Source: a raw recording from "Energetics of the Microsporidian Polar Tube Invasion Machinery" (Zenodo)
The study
The authors film live spores of the microsporidian Anncaliia algerae in a polar tube firing (germination) assay, in media containing 0, 0.5, 1, 2, 3 or 4% methylcellulose, a thickener that raises the viscosity of the medium. The polar tube is the spore's invasion apparatus.

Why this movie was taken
It is one of many clips, several per methylcellulose concentration, collected to compare spores across viscosities. This is Spore 7 of the 0.5% condition. There is a single greyscale panel of transmitted light (exact contrast method uncertain) with no fluorescent marker; brightness reflects refraction and focus, not a label. The field is 62.8 µm wide by 21.2 µm high, at 0.0762 µm per pixel after 2x enlargement. There are 171 frames, 7.59 ms apart (about 132 per second), from 0 to 1.29 s. Time 0 is only the clip start; the germination trigger, its timing and the temperature are unknown. The authors cropped the clip in space and time around one spore, which is not marked; other spores and their tubes may be in view. Light smoothing and a fixed nonlinear contrast curve were applied, boosting faint detail, so grey levels are not linear. Nothing in the frames is labelled.

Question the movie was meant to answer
How do spores and their polar tubes behave over time in medium of this viscosity?

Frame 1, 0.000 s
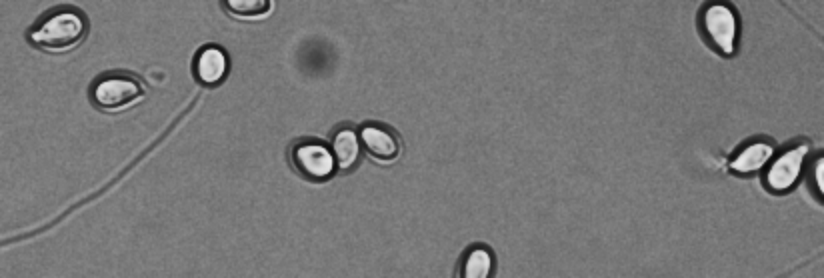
Microsporidia are intracellular parasites, and these *Anncaliia algerae* spores, about 4 µm long, are built to inject their contents into a host cell. From other work, each dormant spore holds a long polar tube coiled beneath its rigid wall and attached at the apical anchoring disc, along with a polaroplast, a posterior vacuole and the infectious sporoplasm. On germination, a pressure rise, probably osmotic, is thought to rupture the apex and drive the tube out, most likely by turning inside out as it lengthens. The sporoplasm and its nuclei then squeeze through it, all typically within a second or two. Methylcellulose adds drag outside the tube, so the experiment asks how firing copes with a more viscous medium, here only mildly thickened.

The population is already mixed at clip start. One spore has fired: a tube at least 20 µm long curves from its end and leaves the field, so its tip and progress cannot be judged. Two fainter, nearly straight threads cross the field's far corners and are probably tubes of other fired spores outside the view. The tubed spore's body is still strongly refractile, which suggests dense contents remain inside, though refractility alone cannot prove it. Most others, including the cluster of three, show bright bodies and no clear tube, consistent with being unfired. Faint material at the tapered ends of two spores could be early discharge, an out-of-focus tube or debris.

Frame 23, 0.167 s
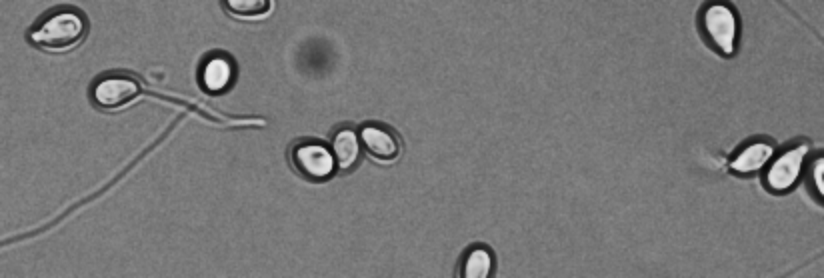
The spore with its tapered end toward the tubed spore germinates here, releasing its stored energy by driving out a polar tube. The tube first shows between 0.053 and 0.083 s, when it is about 1 µm long. By 0.167 s it reaches roughly 10 µm, and it speeds up on the way: about 80 µm/s until 0.144 s, then about 160 µm/s. Drag in 0.5% methylcellulose is therefore not stopping this early phase, and the driving force is still gaining on the resistance. The segment already laid down largely keeps its course while the tip advances and bends, which fits material being added at the tip by eversion, though the inner tube cannot be seen. The spore body stays refractile, so its infectious contents have probably not left yet.

The tubed neighbour stays put until the new tube reaches its tube's base, then shifts by under 1 µm and changes focus, probably from a mechanical push. Its own tube barely moves.

The speck earlier suspected as discharge beside the firing spore stays separate from the tube, so it is probably debris.

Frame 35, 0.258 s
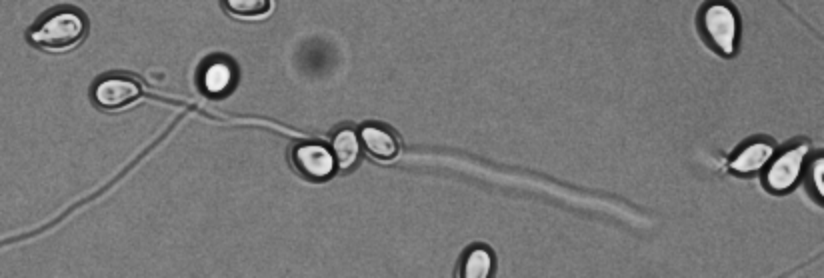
The firing spore keeps everting its polar tube and accelerates hard. Just before it reaches the three-spore cluster at about 0.18 s, the tip is already covering nearly 300 µm/s, and beyond the cluster it runs at roughly 400 µm/s between 0.21 and 0.24 s. On the far side a tip is visible by 0.205 s, blurred in a different focal plane; crossing about 8 µm of cluster in that time needs some 350 µm/s, which fits between the speeds on either side. That timing and the shared course suggest one tube passing over or under the cluster, whose spores barely move. The cluster's far spore firing its own tube is a less likely alternative. On the one-tube reading it is about 40 µm long by 0.258 s. The tip advances only about 3 µm in the last 15 ms, half the earlier rate, which may be the start of deceleration.

The laid-down tube largely holds its course, supporting growth at the tip. Dark patches appear inside the firing spore from about 0.23 s, so its contents are probably rearranging as the coiled tube leaves, though the body remains bright and no cargo is seen emerging. The tubed neighbour shifts slightly more, then settles.

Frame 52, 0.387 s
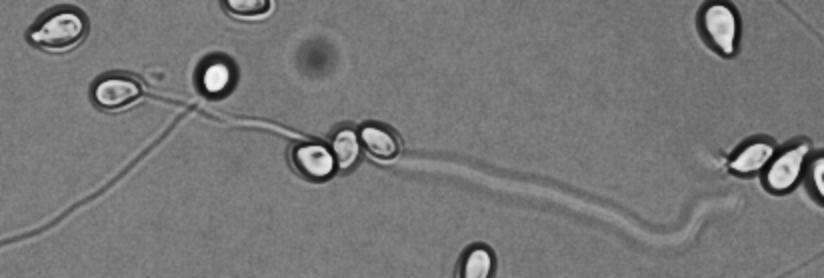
The germinating spore is still everting its polar tube, but much more slowly: the deceleration suspected earlier is now clear. The tube gains roughly 8 µm in 129 ms, about 60 µm/s on average against a peak near 400 µm/s, bringing it to nearly 50 µm on the one-tube reading. Falling spore pressure, increasing resistance along the longer tube and dwindling stored tube could each slow it; the frames cannot separate these.

The tip turns sharply from about 0.28 s, without visible contact with a spore. By 0.387 s the bend behind it has deepened and shifted by about half a micrometre, and the shaft drifts slightly sideways. This part of the tube is therefore flexible and not fixed in place, probably buckling as extension pushes against drag, though tip growth can still supply the new length.

The firing spore stays bright with its dark patches, and no cargo emerges. The material beside the spore nearest the tip is unchanged, arguing against active discharge there.

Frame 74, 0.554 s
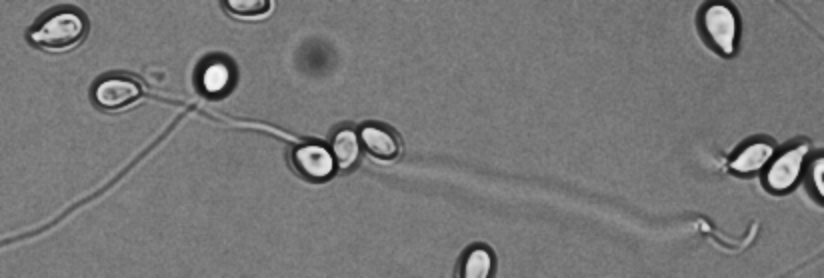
The everted tube's distal end now reorients strongly in three dimensions. From 0.387 to 0.440 s its last few micrometres swing back into a hook about 3 µm across. The loop then appears nearly edge-on at 0.470 s, and by 0.501 s the end points away from the firing spore again. The end sharpens while the shaft blurs further, so the tube bridges different depths; the bright spot at their junction is probably a segment seen nearly end-on. Compression buckling, intrinsic curvature or contact with the glass could produce this.

From 0.501 to 0.554 s the in-focus end lengthens from about 3 to 5.5 µm, its older part nearly fixed while the tip curves. This fits slow residual eversion, roughly 45 µm/s, but rotation into focus could mimic it. The earlier 60 µm/s and 50 µm are therefore projected values, probably underestimates.

The firing spore stays bright and patchy, with no identifiable cargo released, and other spores show no new firing.

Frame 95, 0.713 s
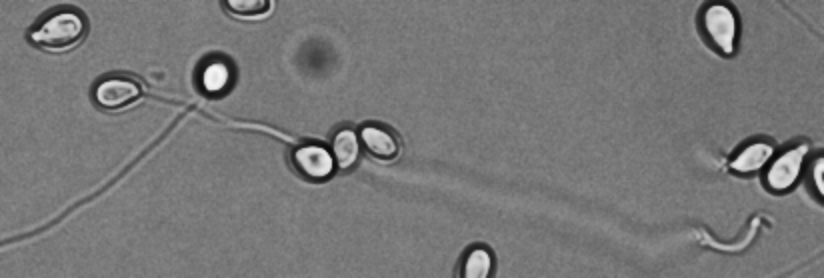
The spore's polar tube now extends only slowly, and its distal end is bending more than it extends. The in-focus end gains only about 1.5 µm of visible length in 159 ms, roughly 10 µm/s, well below the earlier 45 µm/s; tilt into or out of focus could account for some of either figure. Its tip creeps outward until about 0.62 s, then turns over, forming a hook that is plain by 0.645 s and about 1 µm across by 0.713 s. Residual growth against drag or the glass, or a natural curl of the tube, could produce this.

The distal segment also looks brighter and broader. Cargo entering the tube might do that, but a focus change is at least as likely, because the bright spot at the junction spreads along the tube while the shaft blurs further and drifts sideways by up to about a micrometre. The tube therefore still moves in depth.

The firing spore remains bright and patchy, with no droplet at the tip, so sporoplasm delivery is not demonstrated. Its neighbours are unchanged.

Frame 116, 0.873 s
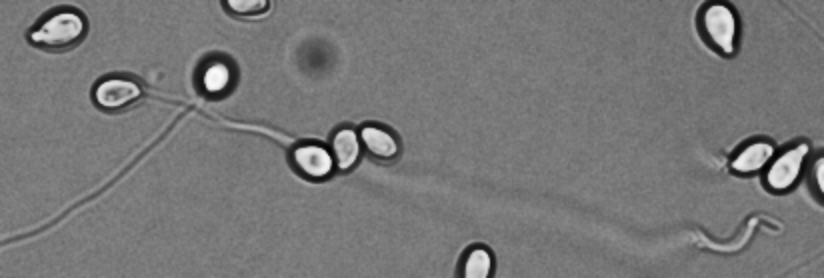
The germinating spore is still everting its polar tube, but only at a crawl. Beyond the sharp bend, the terminal piece lengthens gradually from about 1 to 2 µm over 160 ms, roughly 6 µm/s in projection. The older curved segment behind it nearly holds its shape while the bend shifts back by under half a micrometre. This fits residual growth at the tip, although part of the gain could be the end tilting into focus. The end extends fairly straight instead of curling tighter, so a deflection or kink is possible; but in other work *A. algerae* tubes characteristically end in a J-shaped hook (PMC10468886), so built-in curvature near the tip remains a good explanation.

The terminal piece shows a dark core between bright edges, while the segment behind looks uniformly bright. Different filling could cause this, but so could different depth. Spore outlines darken across the field, so slight focus drift probably explains part of the shaft's fading.

The firing spore keeps its bright, patchy contents, and no droplet appears at the tip. Cargo delivery therefore remains unproven, and no other spore fires.

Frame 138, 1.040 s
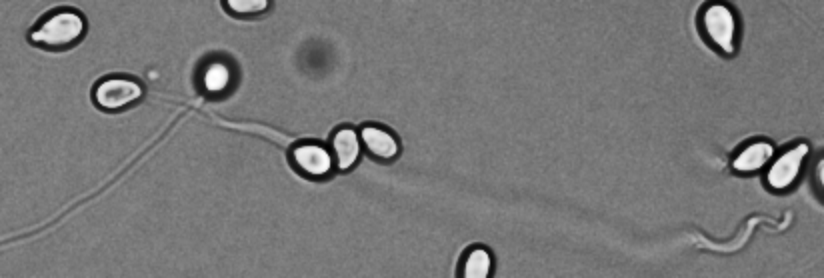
The germinating spore is still everting its polar tube nearly 1 s after the tube emerged. The terminal piece stays about 2 µm long. A bright spot forms at its end by 0.926 s, and from about 0.986 s a new segment turns sharply away, reaching roughly 1.5 µm by 1.040 s. Because the older bends barely move, this is the clearest sign yet that length is added at the tip by eversion.

The new segment grows at about 15 µm/s or a little more, faster than the previous 6 µm/s, but the tip may have been growing along the viewing axis before turning into the image plane. The bright spot becomes tube, so it was probably that turn seen end-on, not a cargo droplet. Successive bends in opposite directions suggest the slow tip is repeatedly deflected, perhaps by the glass, more than following a fixed curl.

The firing spore keeps its bright, patchy contents; cargo delivery remains unproven.

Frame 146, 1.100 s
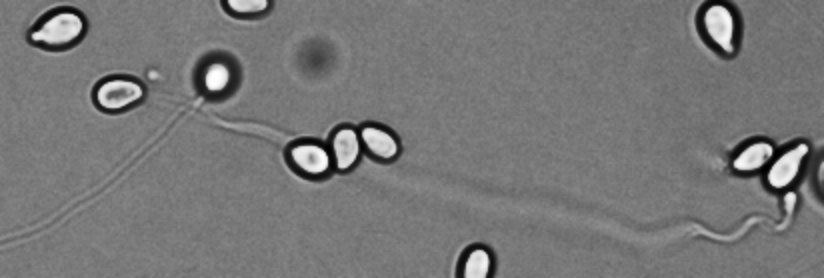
The germinating spore's tube appears to pass from extending to filling or discharging at its tip. The newest segment advances about 1 µm between 1.040 and 1.070 s, roughly 40 µm/s and faster than before, until it reaches the edge of a neighbouring spore. There its outward advance nearly stops, while a bright swelling grows back along the tube from about 0.6 to 1.5 µm long. This is the best candidate so far for arriving or emerging sporoplasm, though it could be tube piling up or tilting against the neighbour, with that spore's dark rim exaggerating its brightness. Nothing shows it entering that spore.

The distal bends flatten as the swelling grows, so the tube is being straightened or shifted. By 1.100 s the firing spore and the nearest cluster spore move slightly toward each other, perhaps pulled by tension in the tube. In other work, tubes shorten as sporoplasm emerges; here shortening is only a possibility. The firing spore's dark patch looks more distinct, but its body has not emptied.

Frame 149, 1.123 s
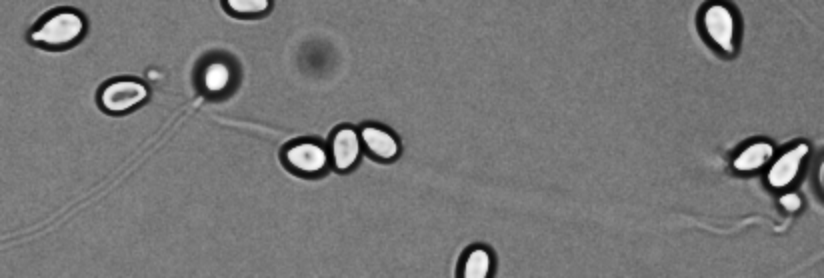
The germinating spore's tube now appears to discharge cargo. Between 1.100 and 1.123 s the elongated swelling at its tip gathers into a compact, rounded, strongly refractile body about 1.5 µm across, pressed against the neighbouring spore. It is probably sporoplasm rounding up as it leaves the narrow tube, and that shape makes my earlier alternatives of piled-up or tilted tube less likely. It stays outside the neighbour, so this is delivery onto an obstacle, not infection.

The proximal tube loses its waves and is almost straight by 1.123 s, as the firing spore and nearest cluster spore each move about 0.3 µm closer together. Slack is lost although its ends approach, so this stretch must be shortening or sliding, probably under tension. Most of the tube also becomes thinner and fainter, abruptly after 1.115 s; cargo clearing the lumen could explain this, though a depth change may contribute.

The firing spore's dark patch becomes sharper inside a still-bright rim, so a bright body does not prove undelivered cargo.

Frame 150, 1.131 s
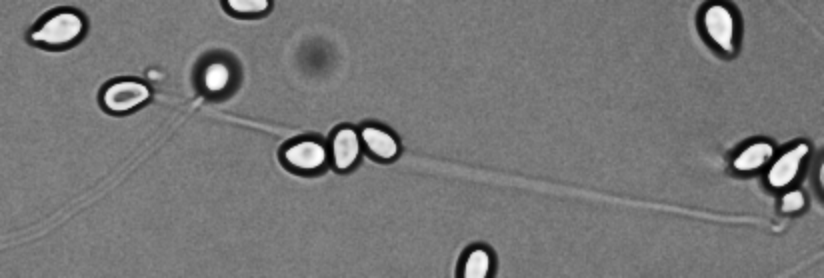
The germinating spore's tube pulls taut along most of its length within one 7.6 ms frame, while its cargo is still coming out. The straightening seen earlier near the spore now reaches the distal tube, which loses its waves and runs nearly straight from the cluster to the small hook beside the cargo. That end barely moves, so the slack was not taken up by stretching toward the neighbour. Tube shortening is a likely cause, as reported when sporoplasm emerges in other work (PMC10931468), although slack in depth could also have been drawn in.

The tension appears to act on the spore end and the middle: the firing spore shifts about 0.2 µm along the tube's line, and the nearest cluster spore shifts and rotates by roughly 10°. Tautening on both sides of the cluster strengthens the one-tube reading.

The cargo gains roughly 30% in projected area in this single frame and becomes angular. More sporoplasm is therefore probably still emerging, and an irregular outline is usual for sporoplasm newly attached to a tube tip (PMC10865828). The blurred shaft comes into focus as it straightens, but the distal stretch that was already sharp stays at about half its former contrast, so loss of cargo from the lumen, as well as depth, probably dims the tube. The cargo remains outside the neighbour.

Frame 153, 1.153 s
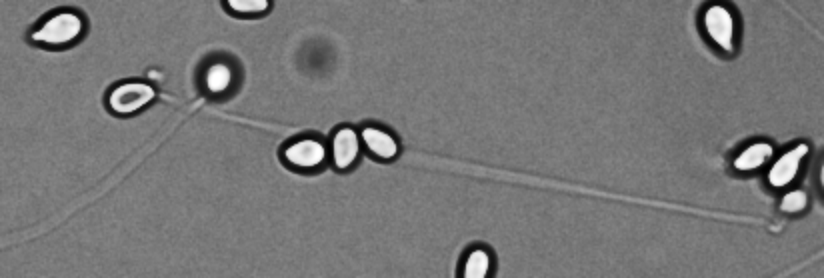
The fired spore is now being hauled toward its own tube while the last of its cargo gathers at the tip. It moves about 0.4 µm along the tube's line in 22 ms, a steady 18 µm/s or so, while the hook and cargo at the far end shift much less. With the distal tube already nearly straight, little visible slack remains to take up, so this strengthens the case for real tube shortening, perhaps elastic recoil as cargo and pressure leave. Some of the shortening could still be tube drawn in from depth. The spore yields only slowly, so either drag or some attachment is resisting the pull.

The speck by its apex stays put as the spore slides past, confirming it is unattached debris. The tubed neighbour follows late by about 0.1 µm, with a refocusing of its tube, probably through contact with the moving tube.

The cargo enlarges by a further fifth or so in projected area, more slowly than before, and loses some of its angularity but remains outside the adjacent spore. Continued arrival of sporoplasm, or swelling of what has arrived, could explain the gain. The fired spore's dark interior stays sharply bounded within a bright rim, consistent with partial emptying.

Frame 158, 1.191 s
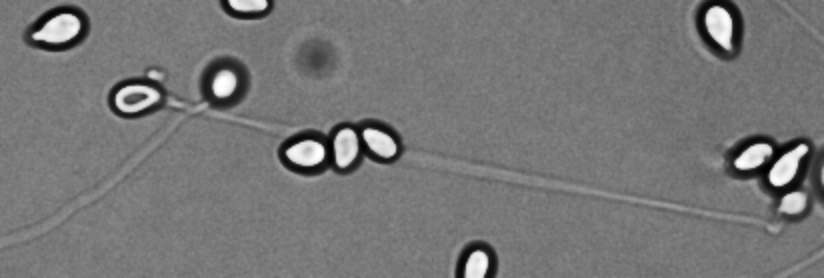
The shortening tube now drags the tubed neighbour along with the spore that fired it. The fired spore moves another 0.4 µm or so toward its tube, mostly before about 1.17 s, so it slows below the earlier 18 µm/s. The neighbour instead speeds up slightly, travelling about 0.6 µm diagonally as its tube base shifts with it where the two tubes cross. A gap remains between the spore bodies, so the fired spore is not pushing it directly. The sliding or tightening tube has probably caught it at the crossing, and hauling this extra load may help slow the fired spore, although fading recoil would do the same.

At the far end, the hook opens into a shallower bend while the cargo shifts only about 0.1 µm, consistent with continued tension. The cluster barely moves, so the tube probably slides past it. The cargo stays outside the adjacent spore, and the fired spore keeps its dark interior and bright rim, with no further emptying evident.

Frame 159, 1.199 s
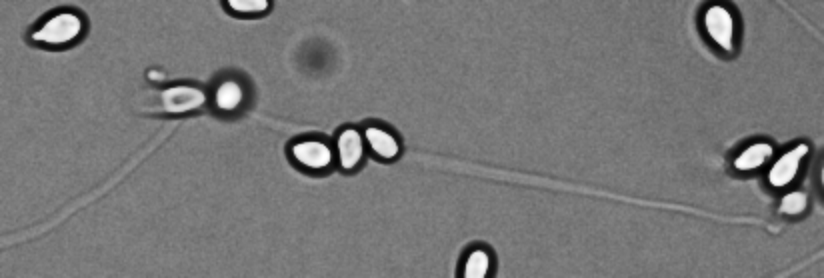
The fired spore suddenly snaps toward its own tube, jumping about 3.5 µm in one 7.6 ms interval. That is at least 450 µm/s, some twenty-five times its earlier creep, and streaks behind it record movement during the exposure. Isolated spores and the debris speck stay put, ruling out bulk flow. The tube therefore probably stored elastic tension that was released when a restraint gave way, either an adhesion to the glass or the snag at the tube crossing.

The spore's body now meets the tubed neighbour, which shifts about 0.9 µm. The nearest cluster spore moves about 0.5 µm away from the fired spore and rotates by some 17°. This undoes most of the displacement and turn it acquired as the tube tightened, so it is probably springing back as the pull on it is released, although a push from tube sliding distally could add to it. Gentle waves return near the hook, suggesting tension there has dropped and slack has been passed along. The cargo hardly moves and remains outside the adjacent spore. The fired spore keeps its dark interior and bright rim, so the jump did not visibly empty it further.

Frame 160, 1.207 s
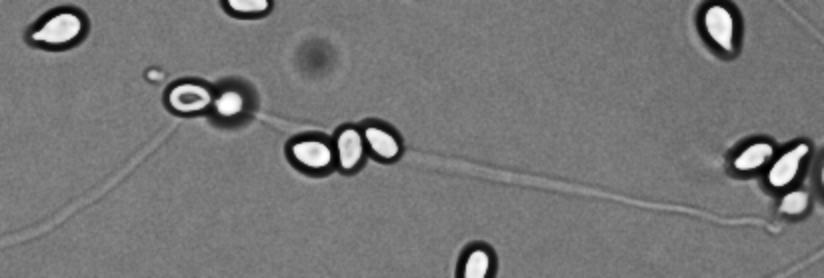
The fired spore's recoil slows abruptly: it moves only about 0.5 µm farther along its tube, roughly 65 µm/s against at least 450 µm/s in the previous interval, and its outline is sharp again with no trailing streaks. Inertia is negligible for a spore this small, so its speed follows the net pull from moment to moment, and this pull has dropped but not vanished. The likely reasons are that most of the freed tension is spent, as the loose, slightly more pronounced waves in the distal tube suggest, and that the tubed neighbour now blocks its path.

That neighbour moves about 0.6 µm mostly sideways to the fired spore's motion, toward the line of the proximal tube. It is probably rolling or being deflected by contact or by the crossing tube, which would also explain its changed, out-of-focus shape.

The fired spore's crisp dark core inside a bright rim reflects the end of motion blur, not fresh emptying. The cluster and cargo barely move, and the cargo remains outside the adjacent spore.

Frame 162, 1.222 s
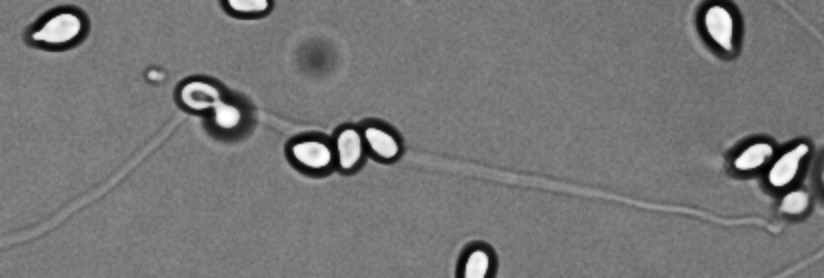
The fired spore is still being pulled in, and the tubed neighbour is being pushed out of its way. The fired spore advances about 0.8 µm in two nearly equal steps, roughly 55 µm/s, hardly slower than in the interval before. In a medium where motion needs continuing force, this steady pace implies that some pull remains, probably residual tube tension.

The neighbour moves about 1 µm almost at right angles to that advance, while the fired spore tilts its apical end toward it, by perhaps 15 to 20°, so the pair pivots as one. Contact between rounded spores, aided by the crossing tube, could turn the pull into this rotation. The visible base of the neighbour's tube shifts with them. The bright bridge between the bodies is probably optical overlap at the contact, not transfer of contents.

The cluster, the wavy distal tube and the cargo barely move, so motion is now confined to the spore end. The fired spore's dark core persists.

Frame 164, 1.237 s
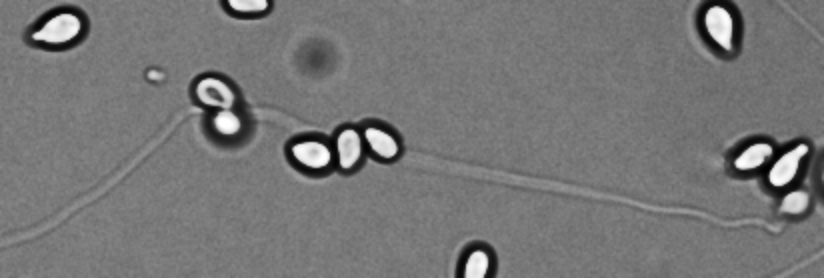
The fired spore is still advancing, but the tube immediately ahead of it is going slack. Over 15 ms the spore moves about 1.2 µm toward the cluster, roughly 80 µm/s and slightly faster than before, while turning a further 20° or so. The proximal tube, nearly straight at 1.222 s, bows sideways by about 0.7 µm. A taut tube would not arch like this, so my view that residual tension along it sustains the advance is weakened. Elastic unbending of the crossed tubes or of the hidden tube base may be turning the pair instead, though out-of-plane tension cannot be excluded.

The tubed neighbour moves about 0.6 µm crosswise, slowing in the second half, while the visible base of its tube shifts the opposite way, with the fired spore. It is therefore probably rolling, with its tube caught at the crossing. The bright bridge nearly vanishes as the spores reorient, supporting optical overlap.

The cluster, distal tube and cargo stay put, and the fired spore's dark core persists without visible further emptying.

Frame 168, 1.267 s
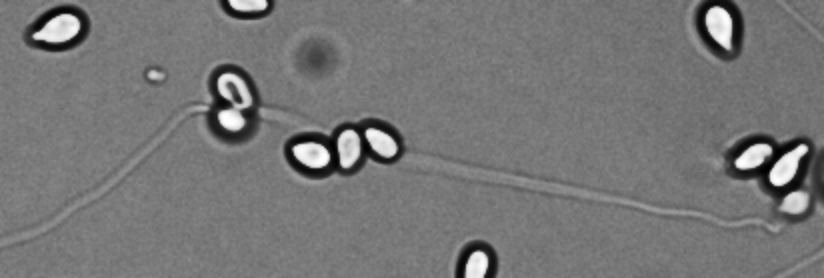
The fired spore keeps travelling toward the cluster, but its recoil is weakening. It covers about 1.5 µm in 30 ms, roughly 50 µm/s against 80 before, while turning another 20° or so. Its posterior end moves slightly farther than its apex, so it is mainly translating with a modest pivot, and some directed force must still act.

The tubed neighbour's crosswise motion has almost stopped. It pauses, then from about 1.252 s follows the fired spore by only about 0.4 µm, so the fired spore is slipping or rolling past it while dragging it along. The base of the neighbour's tube is drawn in the same direction and bends more sharply, supporting a catch at the crossing.

The fired spore's tube ahead remains gently bowed, slightly flatter and clearer; weak tension or elastic unbending could therefore still drive the motion. The dark core narrows as the spore turns, probably through changing orientation, not fresh emptying. The cluster, distal tube and cargo stay put, so the cargo is still outside the adjacent spore.

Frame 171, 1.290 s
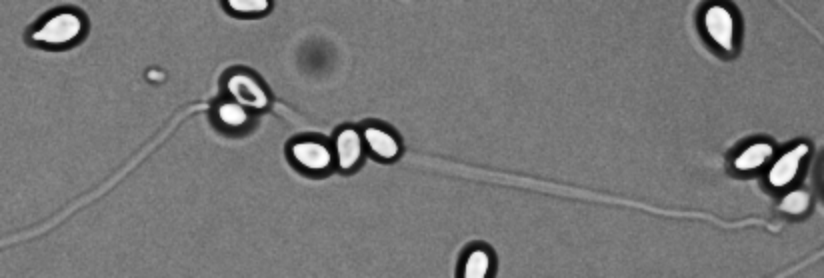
The fired spore's recoil is fading but not finished when the clip ends. It moves about 1 µm toward the cluster in 23 ms, slowing from roughly 55 to 25 µm/s. Its rotation has reversed: after swinging steadily apex-first toward the neighbour, it now turns back by about 15°. Its long axis thereby comes closer to the line of its emerging tube, whose base swings with the apex and steepens without buckling. This favours elastic unbending of the tube base, alongside weak residual tension, as the remaining drive, and suggests the earlier turning was forced on the spore by the obstacle it has now slid past.

The tubed neighbour moves again, about 0.4 µm crosswise against the fired spore's flank as that spore slides by. Its own tube hardly moves, so contact or strain at the crossing probably draws it in.

The cluster, distal tube and cargo stay put. The dark core broadens as the body turns, probably from orientation rather than further emptying. In 0.5% methylcellulose this spore thus fired a long tube and probably delivered sporoplasm, but infection is not shown, and one spore cannot reveal viscosity's effect.

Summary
A microsporidian spore stores a coiled polar tube and, from other work, everts it under pressure to carry sporoplasm into a host cell. Here one *A. algerae* spore germinates, its tube emerging between 0.053 and 0.083 s. Extension accelerates from about 80 µm/s to nearly 300 µm/s by 0.18 s and about 400 µm/s at 0.21–0.24 s as the tube passes a three-spore cluster, assuming this is one tube. By 0.387 s it is nearly 50 µm long in projection and slowing, then it creeps and bends until about 1.07 s. A swelling at the tip rounds into a refractile body by 1.123 s, probably sporoplasm, outside an adjacent spore, and its projected area grows by about three-quarters before levelling off by about 1.19 s. Meanwhile the fired spore gains a sharply bounded dark core and the tube loses contrast. The tube pulls taut by 1.131 s, probably by shortening, and draws its spore forward. At 1.199 s the spore snaps about 3.5 µm and meets an already-fired neighbour, while the nearest cluster spore springs back. The pair pivots, then the fired spore turns back toward the line of its tube, slowing but still moving at 1.290 s. No other spore is seen to fire.

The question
The movie answers it partly. In 0.5% methylcellulose, one spore completes most of the firing sequence: rapid eversion (0.083–0.258 s), deceleration (0.387 s), slow tip growth (to 1.070 s), probable sporoplasm release (from 1.100 s) and recoil (1.131–1.290 s). Drag at this viscosity therefore prevents neither long-tube extension nor probable delivery. The order matches earlier work, in which the tube elongates, pauses while sporoplasm passes and shortens after it emerges (PMC10931468). A spore filmed without methylcellulose (Spore 12) shows the same steps, with a similar peak near 400 µm/s, a curled slow-growing tip, a rounded body at the tip, a dimmed tube and a hauled-in spore. Another 0.5% spore (Spore 6) fires a tube but shows no rounded body at its tip by 2.7 s, so outcomes vary within one condition. Lengths and speeds are projected, and the tube is out of focus or hidden in places, so both are probably underestimates. Cargo is not followed through the tube, its identity is unlabelled, and there is no host cell. A few clips cannot show what thickening changes.

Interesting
The fired spore is pulled along its tube after probable cargo release, then snaps forward at 450 µm/s or more. The tube may store elastic tension, freed when an adhesion or tube crossing gives way. The unthickened spore is also hauled about 4 µm toward its tube as the body forms, so the pull itself needs neither methylcellulose nor a crossing tube. I am fairly confident of stored tension, but not of the restraint. Isolated spores on non-stick glass, with laser cutting of the tube, would test this.

The tip keeps growing for about 0.7 s after the fast phase, repeatedly changing direction. Low residual pressure could leave it easily deflected by the glass, but *A. algerae* tubes are reported to end in a J-shaped hook (PMC10468886), so built-in curvature may contribute. Late growth is likely, its cause uncertain. Three-dimensional imaging in deep and shallow chambers would separate glass contact from intrinsic curl.

The fired spore's dark core becomes distinct around the time cargo appears, but its rim stays bright. Focus drifts here, yet the same core opens in the unthickened spore at steady focus, so it probably marks real loss of contents. In *Nosema bombycis* the posterior vacuole stays behind in the emptied coat (PMC10865828), so the core could be that vacuole or space left by departing cargo. Confidence is moderate that it is real and low about which. Vacuole-membrane and nuclear dyes, imaged together, would test both.

